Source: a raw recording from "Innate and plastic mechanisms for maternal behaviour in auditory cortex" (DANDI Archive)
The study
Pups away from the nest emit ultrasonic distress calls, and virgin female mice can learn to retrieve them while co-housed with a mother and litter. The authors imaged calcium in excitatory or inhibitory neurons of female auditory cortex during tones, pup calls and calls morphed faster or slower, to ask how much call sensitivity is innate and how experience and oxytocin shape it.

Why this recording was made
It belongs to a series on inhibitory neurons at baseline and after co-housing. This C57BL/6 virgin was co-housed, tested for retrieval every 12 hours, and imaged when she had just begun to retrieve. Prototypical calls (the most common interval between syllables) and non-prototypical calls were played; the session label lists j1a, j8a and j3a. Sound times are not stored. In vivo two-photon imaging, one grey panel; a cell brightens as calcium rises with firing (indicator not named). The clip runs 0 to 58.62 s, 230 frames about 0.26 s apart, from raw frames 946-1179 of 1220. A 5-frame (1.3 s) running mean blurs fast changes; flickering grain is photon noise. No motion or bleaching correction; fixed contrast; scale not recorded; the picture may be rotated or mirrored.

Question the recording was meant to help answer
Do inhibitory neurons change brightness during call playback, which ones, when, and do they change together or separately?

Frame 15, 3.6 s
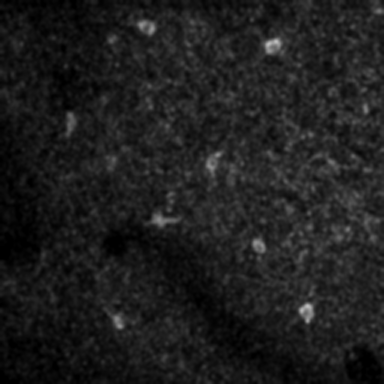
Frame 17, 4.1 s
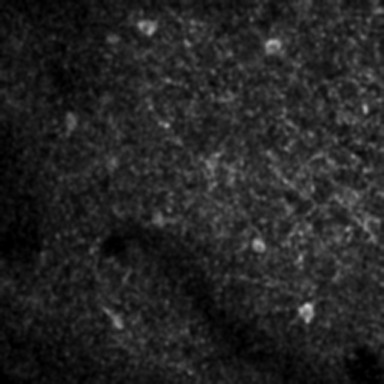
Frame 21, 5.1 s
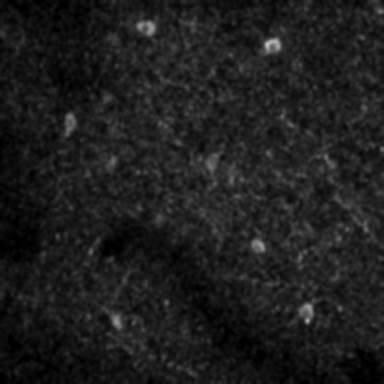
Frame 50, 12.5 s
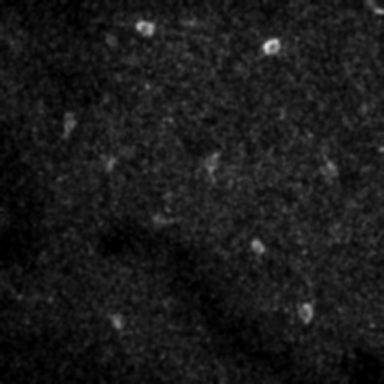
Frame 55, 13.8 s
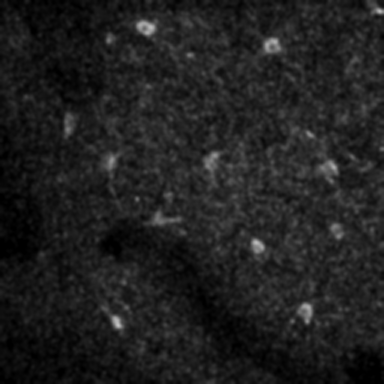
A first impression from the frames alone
Neuropil of inhibitory cells brightens on the inferred trial cycle while most somata do not. Seen: fine processes brighten within about a second near 4.1, 14.6, 35.3, 45.1 and 55.3 s, spaced by about 10.2 s or twice that. Some somata change, but there is no shared somatic rise. Inference: sound may drive synaptic or axonal calcium in processes whose somata are out of plane or stay subthreshold. The fixed cycle comes partly from another recording of this field. A sound-locked jolt could contribute, although the first rises begin without sideways movement.

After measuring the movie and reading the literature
Inhibitory fibres brighten on a ten-second clock
In one mouse's hearing cortex, the tissue of fine branches of inhibitory nerve cells brightened clearly at 11 of 17 moments spaced 10.24 seconds apart, probably when pup calls were played, but no sound record exists and small depth shifts of the brain may add to the effect.

What cannot be tested comes first: no sound log, structural channel, unaveraged data or behaviour exists here, so the cause of the brightening is inferred. The axial-movement test came out partly against a pure calcium reading.

What is seen is a clock. With somata masked, the neuropil of this clip peaks at 4.4, 14.6, 35.3, 45.3 and 55.5 s, phase 5-6 of a 40-frame, 10.24 s cycle in raw frames. Only three of the six slots clearly exceed off-clock times; one is empty and two are weak. The largest mean rise, at 29.7 s, is off the clock and accompanies movement, which the first reader did not list. All parts of the field rise, the right more.

The same phase is first of 40 in a second recording of this field and in the naive recording of the same mouse. Altogether 11 of 17 slots are clear in NV33 and 1 of 17 in two other mice. Smoothed surrogates make chance unlikely. The claim therefore covers one mouse, and co-housing did not create the effect, since it is present, more weakly, at baseline.

Is it calcium? Sideways movement does not explain it: the three largest rises in the second recording move 0.3 px or less, though in this clip the largest slot does move. Depth is less secure. Soma shape changes beyond expectation at raw 285 and 365 and borderline at 965 and 1005. It is ordinary at 1125 and 245, where neuropil still peaks at +24% and +81%. Those two clean events carry the calcium argument. The fine pattern recurs between recordings (r 0.35 against 0.11 at most off the clock), but a repeated depth shift could also do that, and the weak events barely share it.

Somata follow the clock less, not never: 1 of 12, 3 of 12 and 4 of 19 lock upward in the NV33 recordings, none of 42 elsewhere. At 14.6 s two thirds of somata rise. A clean neuropil-only response is therefore not shown.

Sound-evoked arousal is a live alternative to hearing. Neuropil more reliable than somata is known in visual cortex, and cell-class-restricted neuropil that brightens as a whole is known in striatum. What is left is a new case: inhibitory-labelled auditory cortex on an inferred pup-call clock. A weak every-third-slot pattern is only a lead.

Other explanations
(a) Axial jolt, main cause about 20%, contributor likely. FOR: the axial test partly went against calcium alone. Soma shape correlation falls below nearly all off-clock times at raw 285 (0.75), 365 (0.89) and 965 (0.93, 3rd percentile), and is marginal at 1005 (6th percentile); adding the neuropil change over unchanged somata predicts medians of 0.89, 0.95, 0.97 and 0.97. The time course is brief and symmetric. AGAINST: at 45.3 s (raw 1125) and rec_15980896 raw 245 shapes are ordinary (28th and 22nd percentile) while neuropil peaks at +24% and +81%. Only these two large events are clean.
(b) Lateral jolt (<10%): in rec_15980896 the slots with most movement (1.7, 3.2 px) have the smallest rises and the three largest move 0.3 px or less. Against this, in the main clip the largest slot moves most.
(c) Sound-evoked movement or arousal, about 30% within the calcium account: the off-clock 29.7 s event with movement shows such a rise can occur without the clock.
(d) Chance or phase picking: unlikely.
(e) Out-of-focus light: contributes; the vessel region rises too (135 to 188; 141 to 309).
(f) Haze from somata outside the plane: possible for the diffuse part.
(g) Processing: the 5-frame mean blurs each rise to at least 1.3 s and spreads its onset two frames early; it cannot by itself create a 40-frame clock (surrogates keep the smoothing). The 234-frame excerpt gives only 5-6 slots per movie. Lack of axial correction is the real risk.

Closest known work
Nearest opened: PMC5519560. In mouse V1, neuropil patches respond to gratings more reliably than adjacent somata and coherently over 200 um. Same: neuropil more stimulus-locked than somata. Differs: vision, OGB or Thy1-GCaMP6s, interneurons excluded. Left as new: labelling restricted to inhibitory cells, auditory cortex, an inferred pup-call clock, one mouse.
PMC6338468 (opened): neuropil of striatal cholinergic interneurons alone brightens across the field and precedes somata; attributed to back-propagating spikes. Same: cell-class-restricted neuropil. Differs: striatum, no sounds, microendoscope.
PMC9905016 (opened): small sound-evoked movements predict sound-evoked V1 and hippocampal activity; supports rival (c).
PMC6226614 (opened): auditory-cortex NDNF interneurons; no neuropil result in the passages seen.
PMC8387235 (opened): auditory-cortex photometry in co-housed virgins; bulk signal.
PMC4460767 (not opened): VIP responses in A1.

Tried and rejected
Lateral motion as sole cause. Other periods 30-55: 40 best in all three NV33 movies. Generality: NV28 and NV41 show no locking of neuropil or somata, though NV28 has large off-clock neuropil events, so the test can see such events; another trial clock there is not excluded. My first by-eye statement that somata keep their shape at raw 965 was withdrawn after measurement. A loose 44-spot ROI set mixed neuropil knots with somata and was dropped. Naive versus co-housed amplitude was not compared: different brightness, contrast and date.

